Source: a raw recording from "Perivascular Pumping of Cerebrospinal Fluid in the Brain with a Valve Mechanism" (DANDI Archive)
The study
Penetrating branches of the middle cerebral artery were imaged by two-photon microscopy in living mice, at 0 and 100 µm depth, with air puffs to the whiskers to study the blood-flow response to neural activity. The project asks how arterial wall motion could move cerebrospinal fluid along the spaces around these vessels.

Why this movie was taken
It is one of many such recordings and was not chosen for what it shows, so it may be uneventful. It shows the cortex of a male C57BL/6JRj mouse (no. 309, 104 days old), recording 7, upper plane (0 µm). FITC dye in the blood makes vessel lumens bright, so lumen width reports vessel diameter; the vessel wall and surrounding fluid are not labelled. There is one grayscale panel. The round profile near the centre is the penetrating artery in cross-section; the other vessels are not identified. Baseline is 0 to 30 s, air puffs 30 to 60 s (protocol timing), no stimulus 60 to about 91 s. Each of the 180 frames averages 30 raw frames (about 0.5 s), so heartbeat pulsation is not resolved. Contrast is fixed; motion and bleaching are uncorrected. It is a single plane, so tissue shifts can also change what is seen. Comb-like edges are a scan artefact. Scale is not recorded, and the picture may be rotated or mirrored.

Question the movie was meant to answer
Does the width of the penetrating artery's lumen change across the baseline, air-puff and post-stimulus periods, and if so, when and how?

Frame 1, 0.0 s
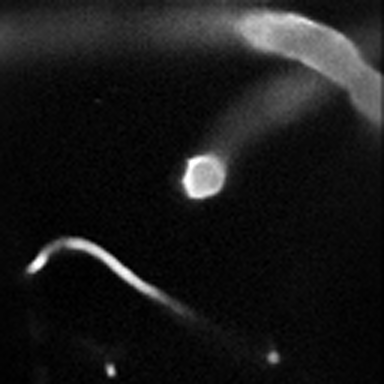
The penetrating artery carries blood from the pial network on the brain surface down into the cortex, and this plane cuts across it as it dives. A blurred limb joining its round profile is probably the feeding surface branch, out of focus, which runs toward the large surface vessel. The thin winding vessel and two small spots are probably capillaries, with lumens roughly a quarter to a third as wide as the artery's.

Smooth muscle rings the artery in an unlabelled wall, and its tone sets lumen width. In other work, whisker stimulation activates barrel-cortex neurons, whose signals, with those of astrocytes and endothelium, relax this muscle within seconds. The artery then widens and flow rises, and its outer wall could displace fluid in the surrounding space. The puffs from 30 to 60 s test that response.

At the start of baseline the artery is open and perfused, its lumen nearly round but slightly angular on one side. FITC is brighter along the lumen edge than in the core, probably because red cells, which exclude dye, crowd the centre and leave a plasma layer at the wall. The dye stays inside the vessels, with no visible leak. One frame gives a reference width, but cannot show whether tone is steady.

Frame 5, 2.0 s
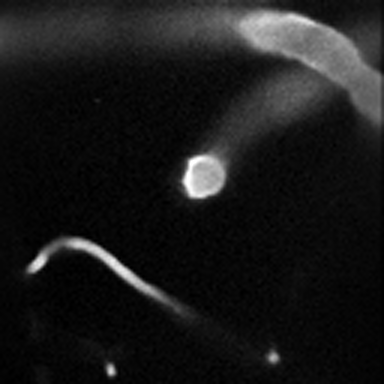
The penetrating artery holds its tone steady over these first two seconds of baseline: its lumen keeps the same width and outline in every half-second average, so its smooth muscle shows no net contraction or relaxation. That is a short window. In other work, resting arteries drift slowly (vasomotion, around 0.1 Hz, or one cycle in about ten seconds), and two seconds covers only a fraction of such a cycle.

The angular side of the lumen also persists, so it is probably a lasting feature of the wall or of how the vessel bends here rather than a passing contraction. The brighter rim likewise stays, as expected if flowing red cells keep to the core on average. The probable feeding branch looks marginally brighter where it meets the artery, but a slight shift in focus could do that, and the artery's width does not change with it.

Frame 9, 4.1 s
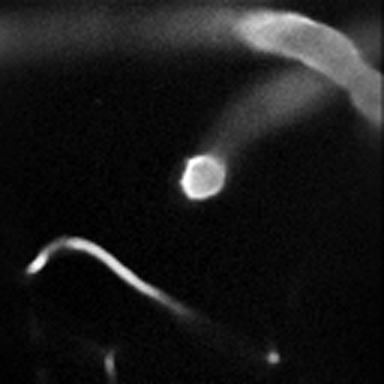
The penetrating artery's smooth muscle may be relaxing very slightly, still well before any puff. The lumen grows a few percent wider from 2.0 to 4.1 s, mostly by its angular side edging outward, while the opposite edge hardly moves. A slow, small drift like this could be the start of spontaneous vasomotion. It could equally come from the tissue moving in depth, because the feeding branch and the in-focus part of the surface vessel also change slightly, so I would not yet call it dilation.

One small capillary changes more abruptly. Between 2.5 and 3.0 s its compact bright spot becomes a longer, dimmer streak, which persists. Blood cells may have rearranged in its narrow lumen: a cell excludes dye where it sits, so moving on lets plasma fill that stretch. A depth shift could also bring more of the vessel into view, but the winding capillary and the other spot barely change, so that shift would have to be small.

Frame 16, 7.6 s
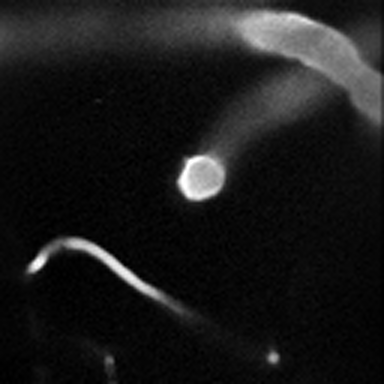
The penetrating artery is probably relaxing on its own: the widening noted at 4.1 s continues to 7.6 s, adding about 6% to its width through the angular side and less across the other direction. Much of that comes in about one second, by 5.1 s, and the rest more slowly. That strengthens the case for spontaneous dilation, perhaps the rising phase of vasomotion, as smooth muscle tone eases. No puff has been given, so this is drift that any later response must exceed.

The angular side again does most of the moving, while the edge nearest the feeding branch stays put. The wall may be held there by the bend or branch, but that is a guess. The winding capillary and one capillary spot keep their place and sharpness, which argues against a large tissue shift. A small depth change could still slice this bending artery differently, and the feeding branch does change slightly.

The streaked capillary keeps its streak, while brighter and darker stretches shift along it from one half-second to the next. At 7.6 s its near end stays bright and the rest darkens, consistent with dye-excluding red cells moving slowly through a narrow lumen, or with slight depth motion.

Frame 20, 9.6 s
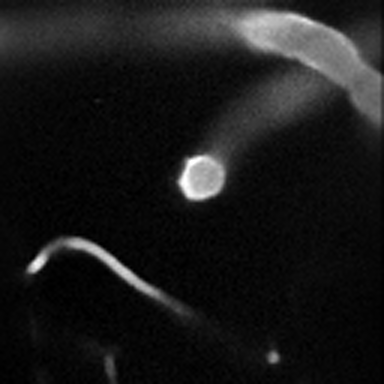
The penetrating artery's slow widening has stopped and may be starting to reverse. From 7.6 to 9.6 s its angular side edges inward by about 2% of the lumen width, while the side nearest the feeding branch stays put. The drift runs in one direction across the interval, but it is near the limit of what can be measured. If real, it would mean smooth muscle tone is returning after a spontaneous easing, as vasomotion would do, though one partial swing does not establish a rhythm. A small change in depth remains possible.

The streaked capillary shows short bright stretches separated by a dark gap at 8.1 s, then a continuous streak from 8.6 s onward. A gap that survives half-second averaging suggests a blood cell paused or crept there, then moved on and let plasma fill the lumen. The winding capillary keeps its course, so a large tissue shift is unlikely.

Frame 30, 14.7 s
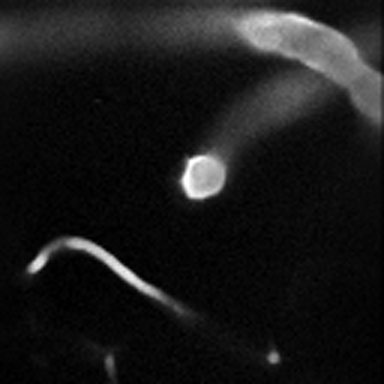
The penetrating artery is probably contracting again. Its lumen narrows gradually by about 3% through the angular side from 9.6 to 14.7 s, and by less across the other direction, which firms up the reversal suspected at 9.6 s. The angular side creeps inward through most of the interval, while the opposite edge moves outward only slightly, so this is more than a sideways shift.

The narrowing so far undoes more than half of the earlier widening. A rise over several seconds and a slower fall, with no puff given, fits one swing of vasomotion, in which smooth muscle relaxes and then regains tone, though one swing cannot show a rhythm. Any puff response must stand out from this baseline variation of several percent.

The winding capillary keeps its course and width, so the change is largely confined to the artery. The surface vessel's in-focus end and the capillary's fading end alter slightly, so some depth motion may contribute.

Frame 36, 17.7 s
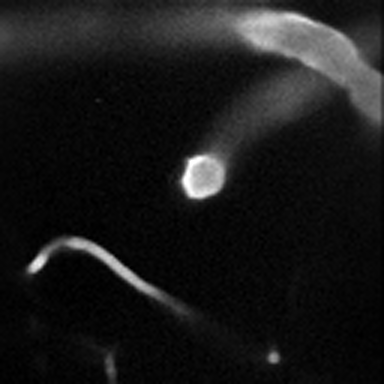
The penetrating artery's contraction runs on for about two more seconds and then stops. From 14.7 s to about 16.7 s the angular side creeps further inward, taking another 2 to 3% off the width through it. The lumen then holds that width to 17.7 s and does not begin a second widening. By now the artery is within about 1% of its average diameter at the start, so the smooth muscle has regained nearly all the tone it lost. The fall took about nine seconds, longer than the rise. A regular rhythm of vasomotion remains unproven, and this could have been a single fluctuation in tone.

The winding capillary keeps its course and width but looks slightly dimmer along its brightest stretch. More red cells in its lumen would exclude dye and could do this, but so could a small depth change: the surface vessel shifts very slightly in the same seconds.

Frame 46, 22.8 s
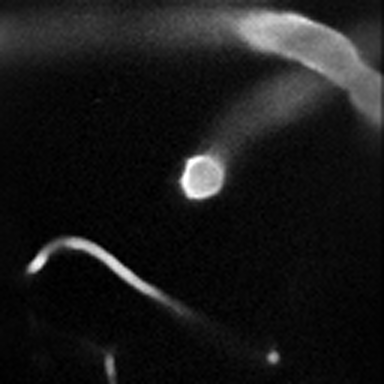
The penetrating artery's smooth muscle holds its tone: from 17.7 to 22.8 s the lumen stays within about 1 to 2% of its width. Both the angular side and the opposite edge end slightly displaced in the same direction, so the artery, or the slice through it, has shifted a little without clearly dilating or constricting. The steady spell begun near 17 s now covers about six seconds. A strong, regular oscillation near 0.1 Hz should have begun another clear swing by now, so the earlier rise and fall looks more like an isolated or irregular fluctuation in tone.

The winding capillary keeps its course and width, while brightness along it and at its near end flickers between frames, probably because the number of dye-excluding red cells in its narrow lumen varies. The streaked capillary ends somewhat brighter, from more plasma there or a small depth change. With seconds left before the puffs, the artery offers a fairly stable reference width.

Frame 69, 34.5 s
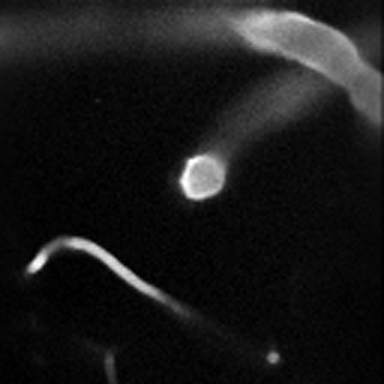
The penetrating artery begins to dilate about two seconds into the scheduled puffs. From 22.8 s through puff onset its smooth muscle holds a steady tone, with the lumen within about 1% of one average diameter and very slightly narrower by 31.4 s. From about 32 s it widens, and by 34.5 s the width through the angular side is about 4% above that low point and 3% above its value at 22.8 s. The rise is still under way.

Smooth muscle may be relaxing to signals from whisker-activated neurons. In other work, air puffs to the whiskers dilate penetrating arterioles to a first peak within five seconds (PMC9780254). Two other recordings of this mouse's artery, one in this plane and one deeper, and two from another mouse begin a larger dilation at about the same time. The size here is still smaller than the spontaneous baseline swing, so timing is the main reason to suspect a response.

Both the angular side and the edge nearest the feeding branch move outward, which weakens my guess that the branch holds the wall there. The streaked capillary brightens and dims both before and after puff onset, so its final dimming is no evidence of a response.

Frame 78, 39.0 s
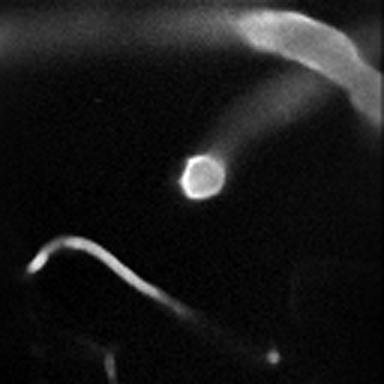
The penetrating artery's dilation peaks and then fades while the scheduled puffs continue. The lumen keeps widening after 34.5 s to a peak at about 36 s, roughly six seconds into the puffs. At that point its average diameter is about 4% above its low point just after puff onset, and its width through the angular side about 7% above. By 39.0 s roughly half of the gain is lost, as the angular side, which made most of the movement, creeps back.

This is probably a weak response to the puffs, with smooth muscle relaxing and then regaining tone. Other recordings of this artery (this plane and deeper) and of one in another mouse widen by about 10 to 25%, peak at 34.5 to 36 s and likewise fade under continued puffs. The larger dilation seen in this same plane also pushes out the angular side most. A coincidental spontaneous swing cannot be excluded, because the unprovoked baseline rise was at least as large. Neural activity is not recorded, so the movie cannot tell why the response is small.

The winding capillary keeps its course and width, so the change is largely confined to the artery. The feeding branch dims slightly and a very faint curved vessel, probably another capillary, becomes a little more visible, so slight depth motion may contribute.

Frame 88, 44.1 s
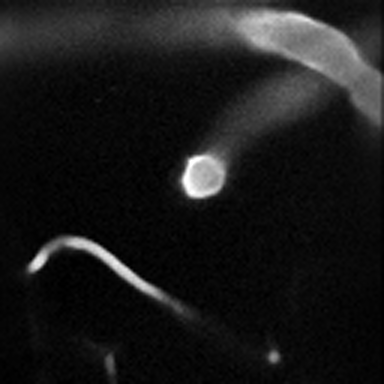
The penetrating artery's smooth muscle goes on regaining tone 14 seconds into the scheduled puffs. From 39.0 to 44.1 s the lumen narrows by about 2% through the angular side, which creeps gradually inward while the edge nearest the feeding branch stays put. The other direction changes by only about 1%. With this, most of the widening that peaked near 36 s has been given back, so the dilation was brief and was not held.

In other work on awake mice, arterioles keep dilating through a 30-second whisker stimulus (PMC9780254). No such second phase is visible here so far. Neurons may adapt to repeated puffs, or the early dilation may have been partly a spontaneous swing, and the movie cannot separate these.

The small capillary spot gains a faint extension and the streaked capillary shifts slightly, so a small depth change may contribute. The winding capillary keeps its course and width, brightening slightly by 44.1 s, within its usual flicker.

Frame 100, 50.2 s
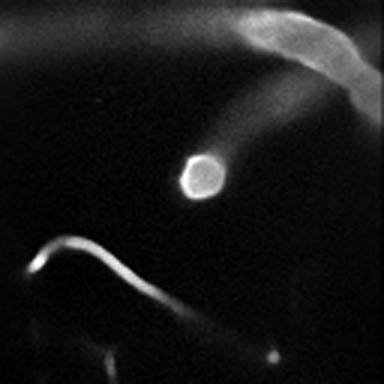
The penetrating artery dilates again, about 20 seconds into the scheduled puffs. Its smooth muscle first goes on regaining tone: from 44.1 to about 48.5 s the lumen narrows by another 2%, back to its width at the start of the recording. From about 49 s it then widens abruptly, gaining about 5% in average diameter and 7% through the angular side by 50.2 s. The angular side does most of the moving, the other direction widens by about 3%, and the edge nearest the feeding branch hardly shifts, so this is more than a sideways displacement.

Smooth muscle may be relaxing in a later phase of the response. In other work, smooth muscle calcium falls a second time 20 to 30 seconds into whisker stimulation (PMC9780254), and a recording of this mouse's artery at 100 µm shows a second dilation late in the puffs. Another spontaneous easing of tone would look the same, and the baseline swing was nearly as large, though slower. The widening rests on the last second alone, so it must persist to count as dilation. The winding capillary keeps its width and nearly its course, which argues against a large tissue shift.

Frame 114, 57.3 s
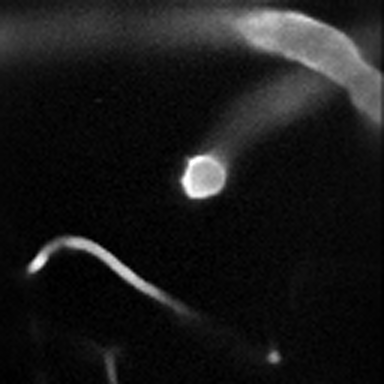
The penetrating artery's second dilation during the puffs peaks and is then mostly lost while they continue. The lumen widens slightly further to a peak at about 51.7 to 52.2 s, when its average diameter is about 6% above its low point near 48 s. From about 53 s smooth muscle regains tone steadily, and by 57.3 s about two thirds of the gain is gone. The angular side moves inward while the edge nearest the feeding branch stays nearly fixed.

The widening therefore lasted several seconds and was not a momentary jerk. This rise was quicker than its fall, as in the rise that peaked near 36 s, and both gains faded under continued puffs. A later phase of the puff response remains possible, but the baseline swing was about as large and had a similar fall, so another spontaneous easing of tone explains it equally well.

As the lumen narrows, its angular side becomes more notched. Uneven contraction around the wall could do this, but so could a slightly different slice through the bend: the streaked capillary also looks more continuous and thinner. The winding capillary keeps its width and course, dimming within its usual flicker.

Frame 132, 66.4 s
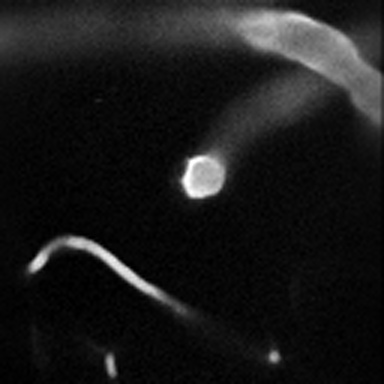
The penetrating artery narrows slightly in the seconds after the scheduled puffs end at 60 s. From 57.3 to about 62 s its smooth muscle holds nearly the same tone. The lumen then loses about 2% of its average diameter and 3% of its width, mostly by 64 s, and stays there to 66.4 s. That brings it back to its width at the start of the recording.

In other work, an artery dilated by whisker stimulation constricts back over several seconds once the stimulus stops. The small fall here has that timing, but most of the second dilation had already been lost before the puffs ended, so little was left to lose. The movement also differs: the edge nearest the feeding branch comes inward while the notched angular side hardly moves, the reverse of the earlier swings. A slow drift in tone or a changed slice through the bend is therefore as likely as a response to puff offset.

The streaked capillary becomes shorter and brighter by about 63 s and stays so to the end of the interval. Plasma and cells may have redistributed in it, but its faint side extension fades too, so a small depth shift is possible and could contribute to the artery's change. The winding capillary keeps its course and width.

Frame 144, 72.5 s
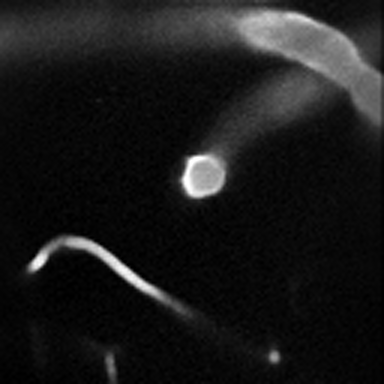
The penetrating artery narrows a little further and then widens again, within 12 seconds of the end of the scheduled puffs. From 66.4 s to about 69 s the lumen loses another 1% of its average diameter, reaching its narrowest point of the recording so far. It then gains about 2%, or 3 to 4% through the angular side, by 72.5 s. Smooth muscle tone may have overshot slightly and eased again. The dip is small and does not show whether it followed from the puffs, because tone also drifted by several percent in baseline.

The streaked capillary changes more. Most of its streak goes dark by 69.9 s, leaving a compact bright spot that is still there at 71.5 s, and by 72.0 s a longer, dimmer streak is back. One or more red cells probably filled that stretch for a second or two, excluding dye, then moved on and let plasma return. The artery's gradual change does not match this abrupt switch, and the winding capillary and the other spot keep their outlines, so a depth shift large enough to do this seems less likely.

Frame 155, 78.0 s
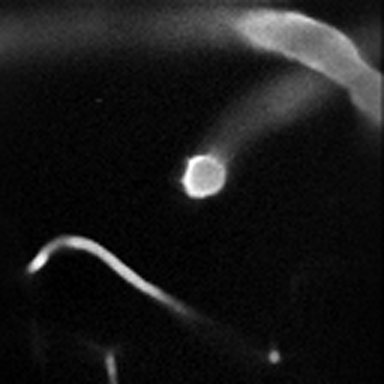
The penetrating artery's smooth muscle holds nearly the same tone, now 18 seconds after the scheduled puffs ended. From 72.5 to 78.0 s the lumen loses only about 1% of its average diameter, close to what can be measured, with both the notched angular side and the opposite edge nearly in place. The small widening that ended the dip near 69 s is therefore not building into another swing like those near 36 and 52 s. The rises so far came at unequal intervals and so look irregular, not like a regular cycle near 0.1 Hz.

The notch looks slightly sharper, but the width hardly changes with it. The feeding branch and the surface vessel's in-focus end also alter a little, so a slightly different slice through the bend explains it better than local contraction. The winding capillary dims slightly along its length without narrowing, within its usual flicker. The streaked capillary keeps the streak it regained by 72.0 s, so no further long gap in its plasma appears.

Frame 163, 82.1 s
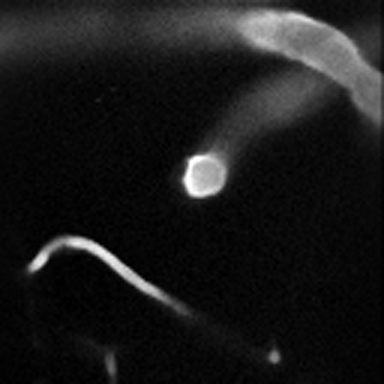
The penetrating artery's smooth muscle still holds its tone 22 seconds after the scheduled puffs ended. From 78.0 to 82.1 s the lumen keeps its width through the notched side to within about 1%, and its average diameter rises by no more than about 1%. The notched side ends very slightly inward and the opposite edge very slightly outward, so the artery, or the slice through it, has shifted without constricting. The steady spell that followed the dip near 69 s now covers about nine seconds.

The streaked capillary stays bright until about 80 s, then dims through 82.1 s without breaking into separate stretches. More red cells along its lumen could exclude dye and do this. A small depth change is at least as likely, because the other capillary spot gains a faint extension and the feeding branch brightens over the same interval. The winding capillary keeps its course and width, ending slightly brighter, within its usual flicker.

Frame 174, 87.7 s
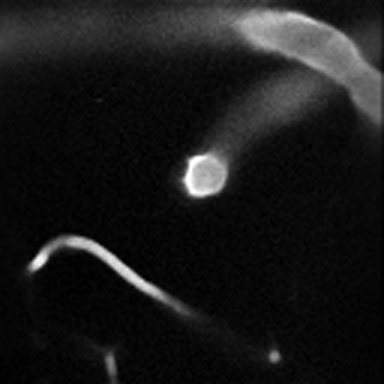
The penetrating artery's smooth muscle still holds its tone almost 28 seconds after the scheduled puffs ended. From 82.1 to 87.7 s the lumen keeps its width to within about 1%. Its notched side and the opposite edge move very slightly the same way, and the capillaries and surface vessel have drifted with them over the past half minute, so this is tissue movement without dilation or constriction. The steady spell since about 73 s now spans 15 seconds. The absence of another swing as large as those in baseline and during the puffs shows that such swings are not a constant rhythm of this artery.

The other capillary spot loses the faint extension it had at 82.1 s, which supports a small, reversible depth change then. The streaked capillary regains a little brightness, so its earlier dimming need not mean more red cells. The winding capillary dims slightly without narrowing, within its usual flicker.

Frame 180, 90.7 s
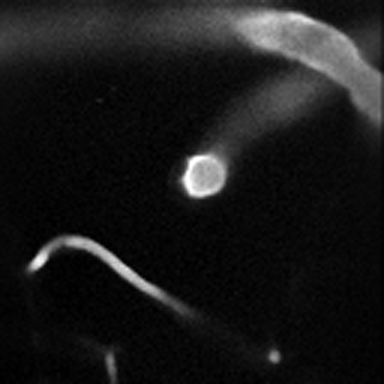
The penetrating artery's smooth muscle ends the recording at nearly the same tone, about 30 seconds after the scheduled puffs ended. From 87.7 to 90.7 s the notched side edges very slightly outward and the side nearest the feeding branch moves a little the same way. The lumen is therefore mostly displaced, and its width changes by no more than about 1%, too little to call dilation.

Over the whole movie the artery made three clear swings in average diameter: about 6% in baseline, peaking at 7.6 s; about 4%, peaking near 36 s; and about 6%, peaking near 52 s. The second began about two seconds after puff onset and peaked when other recordings of this artery do, so it is the best candidate for a puff response. The third could be a later phase of it or a spontaneous swing. The baseline rise shows that the artery relaxes this much without puffs, so one trial cannot settle the cause. After the puffs the lumen only dipped by about 3% to its narrowest at 69 s and partly recovered.

The winding capillary dims by 90.7 s without narrowing, from more dye-excluding red cells or a small depth change.

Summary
The penetrating artery carries blood from the surface network into the cortex. Smooth muscle in its unlabelled wall sets the FITC-filled lumen's width. In other work, whisker-driven neural activity relaxes this muscle within seconds.

Here the artery stayed open and perfused and made three brief swings in average diameter. In baseline it widened by about 6% from 2 to 7.6 s and returned by about 17 s. It was steady up to the puffs at 30 s, began to widen near 32 s, peaked about 4% above its low point near 36 s and had lost most of that by 44 s. It narrowed to its starting width by 48.5 s, then widened by about 6%, most of it within about two seconds, to a peak near 52 s and lost about two thirds of that by 57.3 s. After the puffs it narrowed by about 3% from 62 s to its narrowest at 69 s, recovered about 2% by 73 s and then stayed within about 1%. These swings probably reflect changes in muscle tone. Slight drift and depth motion contribute little to the large ones, because the winding capillary kept its course and width throughout.

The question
The lumen's width does change, and the movie answers the question partly. Frames from 2.0 to 17.7 s show an unprovoked rise and fall at least as large as any later one. Frames from 34.5 to 44.1 s show a small dilation that starts about two seconds into the puffs and fades while they continue. It is the best candidate response: other recordings of this artery in this plane and at 100 µm, and two from another mouse, dilate by about 10 to 25% and peak at 34.5 to 36 s. In other work the first peak likewise comes within five seconds of whisker stimulation (PMC9780254). Frames from 50.2 to 57.3 s show a second dilation, either a later phase of the response or another spontaneous swing. Frames from 66.4 to 72.5 s show a small dip and recovery that may or may not follow from puff offset. One trial with an equally large baseline swing cannot prove the cause, and neural activity was not recorded.

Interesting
The artery's angular side did most of the moving in all three swings, and it also did so in a larger dilation of this same artery in another recording. The wall may be unevenly muscled, or held on the side of the feeding branch. Confidence that the motion is one-sided is good, but a slice through a bend could produce it without uneven muscle. Fast depth stacks with a labelled wall would test it.

All three recordings examined from this mouse, including the 100 µm one, show the artery widening within the first ten seconds, before any puff. The start of a recording may arouse the animal and relax the muscle, but this is a guess from few trials. Tracking pupil and movement would test it.

One small capillary lost continuous plasma signal at 8.1 s and again from 69.9 to 71.5 s. Slow or paused blood cells could exclude dye there. Confidence is moderate for the later gap, when neighbouring capillaries kept their outlines, and lower overall because depth motion may also alter this vessel. Line scans with labelled red and white cells would test it.

The artery's bright rim is stronger on the angular side, away from the probable feeding branch. Flow entering round the bend may push red cells off-centre and leave a thicker plasma layer there. The asymmetry persists, but this cause is a guess, since an oblique lumen could produce it. Labelled red cells and velocity profiles would test it.

